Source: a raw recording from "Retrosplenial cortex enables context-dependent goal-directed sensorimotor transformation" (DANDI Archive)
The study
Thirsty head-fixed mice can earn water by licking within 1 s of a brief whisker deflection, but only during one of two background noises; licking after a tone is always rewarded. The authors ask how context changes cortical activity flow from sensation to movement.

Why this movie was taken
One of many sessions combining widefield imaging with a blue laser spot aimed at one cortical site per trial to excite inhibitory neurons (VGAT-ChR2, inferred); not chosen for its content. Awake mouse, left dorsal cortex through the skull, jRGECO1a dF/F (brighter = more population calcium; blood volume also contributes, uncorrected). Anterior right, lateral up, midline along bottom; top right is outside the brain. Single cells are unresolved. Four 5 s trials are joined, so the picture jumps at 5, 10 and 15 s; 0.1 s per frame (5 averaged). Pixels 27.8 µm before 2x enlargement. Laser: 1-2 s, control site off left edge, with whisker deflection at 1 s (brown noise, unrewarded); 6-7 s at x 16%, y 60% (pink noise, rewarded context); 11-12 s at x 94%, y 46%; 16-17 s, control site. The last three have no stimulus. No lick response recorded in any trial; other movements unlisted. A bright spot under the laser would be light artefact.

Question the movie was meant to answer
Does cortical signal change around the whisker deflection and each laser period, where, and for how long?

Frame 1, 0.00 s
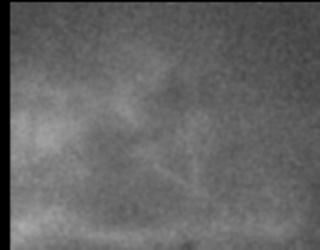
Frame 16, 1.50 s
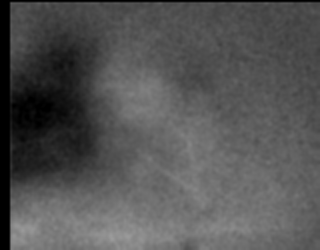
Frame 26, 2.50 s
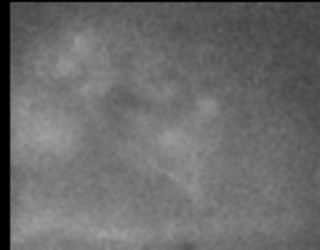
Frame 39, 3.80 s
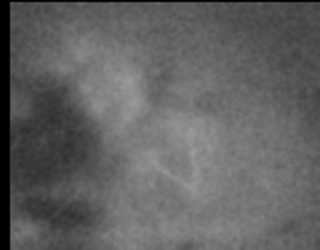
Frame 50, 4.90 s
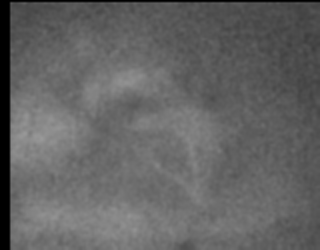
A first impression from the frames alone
The 'control' laser site powerfully suppresses visual cortex. Seen: in both control-laser trials posterior cortex falls within about 0.1 s of light-on, reaches the bottom of the display, stays low for the lit second and mostly recovers within about 0.3-0.6 s of light-off. In trial one the fall begins at the edge nearest the light. It is deeper, wider and longer than the spontaneous dips. Inference: scattered blue light probably drives ChR2-expressing interneurons inside the field, so trials scored as control contain large posterior inhibition, which could bias context or site comparisons. Two trials of one session are shown; the notes report the same drop in other sessions, and its absence from a calcium-insensitive recording.

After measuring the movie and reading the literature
The "off-brain" control laser quiets visual cortex
In two mice whose inhibitory neurons probably respond to blue light, activity in the back of the cortex fell in 6 of 7 trials when the laser was aimed at a spot meant to miss the brain, so these control trials may not be free of inhibition; the cause is untested.

The deciding tests could not be run: jRGECO1a mice without ChR2 lit at this control site, a shielded or masked spot, and visual cortex units. The drop is seen; its cause is inferred.

The study needs laser trials that silence nothing. Half of the trials aim the beam "outside the brain", and Methods call them non-stimulated. Yet in both control trials here the posterior cortex falls by 2.4-3.4% dF/F and recovers within about 0.6 s of light-off. Trial 1 darkens first laterally and at the edge; late frames show a round patch over visual cortex. Spontaneous dips can be as deep, but are smaller and shorter.

Across three movies and two mice, 6 of 7 control trials fall by at least 1.9%, including all four without whisker stimulus. Quiet trials with other spots average -0.3% (p=0.021; p=0.003 if licking trials are included; p=0.014 one-sided within movies). Recovery at light-off also separates them (p=0.006). Two trials weaken the case: one fall is what its high pre-light level predicts, and one trial hardly falls, so 5 of 7 pass both criteria.

Blood and optics fit poorly. The averaged drop starts in the first lit 0.1 s and is gone 0.2 s after the last lit bin. Direct blue light brightens jRGECO1a. The one quiet tdTomato control trial shows a slow, field-wide drift. Fixed percentile subtraction, averaging and smoothing cannot produce the drop; the small excerpt limits its generality.

The likeliest cause is that the beam excites inhibitory neurons at or beyond the frame edge and silence spreads inward. Aimed spots in some quiet trials darken cortex 1.5-4 mm away, though not in all. Blue light halves within 135 um in cortex while inhibition spreads farther through lost excitation, so I favour network spread over the first reader's scatter inside the field. A visual response is the main rival: the patch is V1-shaped, but off-target light raised visual cortex firing elsewhere and other spots changed V1 inconsistently.

The passages read do not report the drop and use these trials as baseline for licking effects and the PCA space; ChR2-negative imaging is described only for wS1 and wM1/2. Nearest is Li et al. (PMC6892606), on spread of inhibition from aimed spots. What is left as new is its apparent presence in an off-brain control. Whether it biases any conclusion is untested: both contexts share the control, and retrosplenial and motor regions did not differ.

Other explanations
1. Visual or retinal response to blue light, about 13%. For: final patch is V1-shaped. Against: V1 changes with other spots are mixed (94,46 +1.0; 94,74 -0.7; 61,31 -0.2; 38,17 -0.9), and 473 nm light in opsin-free mice raised visual cortex firing. Not excluded: the control spot may reach the eyes differently.
2. Spontaneous fluctuation or fall from a high level, about 8%. Explains rec_16214070 trial 2 fully and over half of the raw drop in main trial 1 (expected -1.9 of -3.4), but not the set.
3. Indicator or optical artefact, about 4%. Direct blue light brightens jRGECO1a and exposures are interleaved with pulses. A dimming photochemical effect of weak light was not tested.
4. Blood volume, about 3%. Too fast on average; uncorrected in this movie.
5. Whisker deflection: not the whole cause, since all 4 no-stimulus control trials fall.
6. Remote effect of lit cerebellum or midbrain ChR2 neurons: not testable here; a variant of the main explanation.

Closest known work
Nearest opened: PMC6892606 (opened in part; Li et al. 2019). Same: photoinhibition, including VGAT-ChR2, spreads a millimetre or more past the light by network coupling, with rebound. Differs: spot aimed at cortex, unit recording. Left as new: a drop during a beam meant to be off-brain and used as control.
PMC13707375 (opened in part; Zapit): warns of light spillover to visual areas and scatter at high power in VGAT-ChR2 mice; the passages read do not measure an off-brain control.
PMC11543908 (opened in part): off-target light raises visual cortex activity, probably through the retina; same area, opposite sign.
PMC8457825 (opened in part): mixed side effects near silenced monkey V1.
PMC8116056 (opened in part): masking flash controls.
PMC4686123 (not opened, abstract only): retinal activation by optogenetic light.
Babl et al. 2019, cited in Zapit: not read.

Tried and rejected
Processing: subtracting a fixed 25th percentile per pixel and a session-wide F0 cannot create a within-trial drop; 5-frame averaging blurs onset to 0.1 s; 0.8 px smoothing cannot make a patch of several mm2. Clipping at black hides depth in trial 4 and makes it look flat; trial 1 falls through mid-range values. Joins lie 1 s before light-on. Excerpting is the real limit: four trials per movie, 7 control trials, not a session average; how clips were picked within sessions is unknown.
Against my reading: trial 1 no deeper than a spontaneous V1 dip; rec_16214070 trial 2 explained by its high pre-light level; rec_16214103 trial 3 without a raw drop; quiet 38,17 trial also falls (-1.81), though its spot is near; three of the seven comparison trials contain licking, and dropping them weakens p from 0.003 to 0.021; posterior minus M1 p=0.08 with all seven; V1 alone: 8% of off-light windows are as low as the median control drop. The pre-level regression uses overlapping windows and a baseline from the same trial, so its fractions are approximate and favour neither side cleanly. tdTomato (one quiet control trial, probably no ChR2) separates neither calcium from ChR2 nor visual from direct causes.

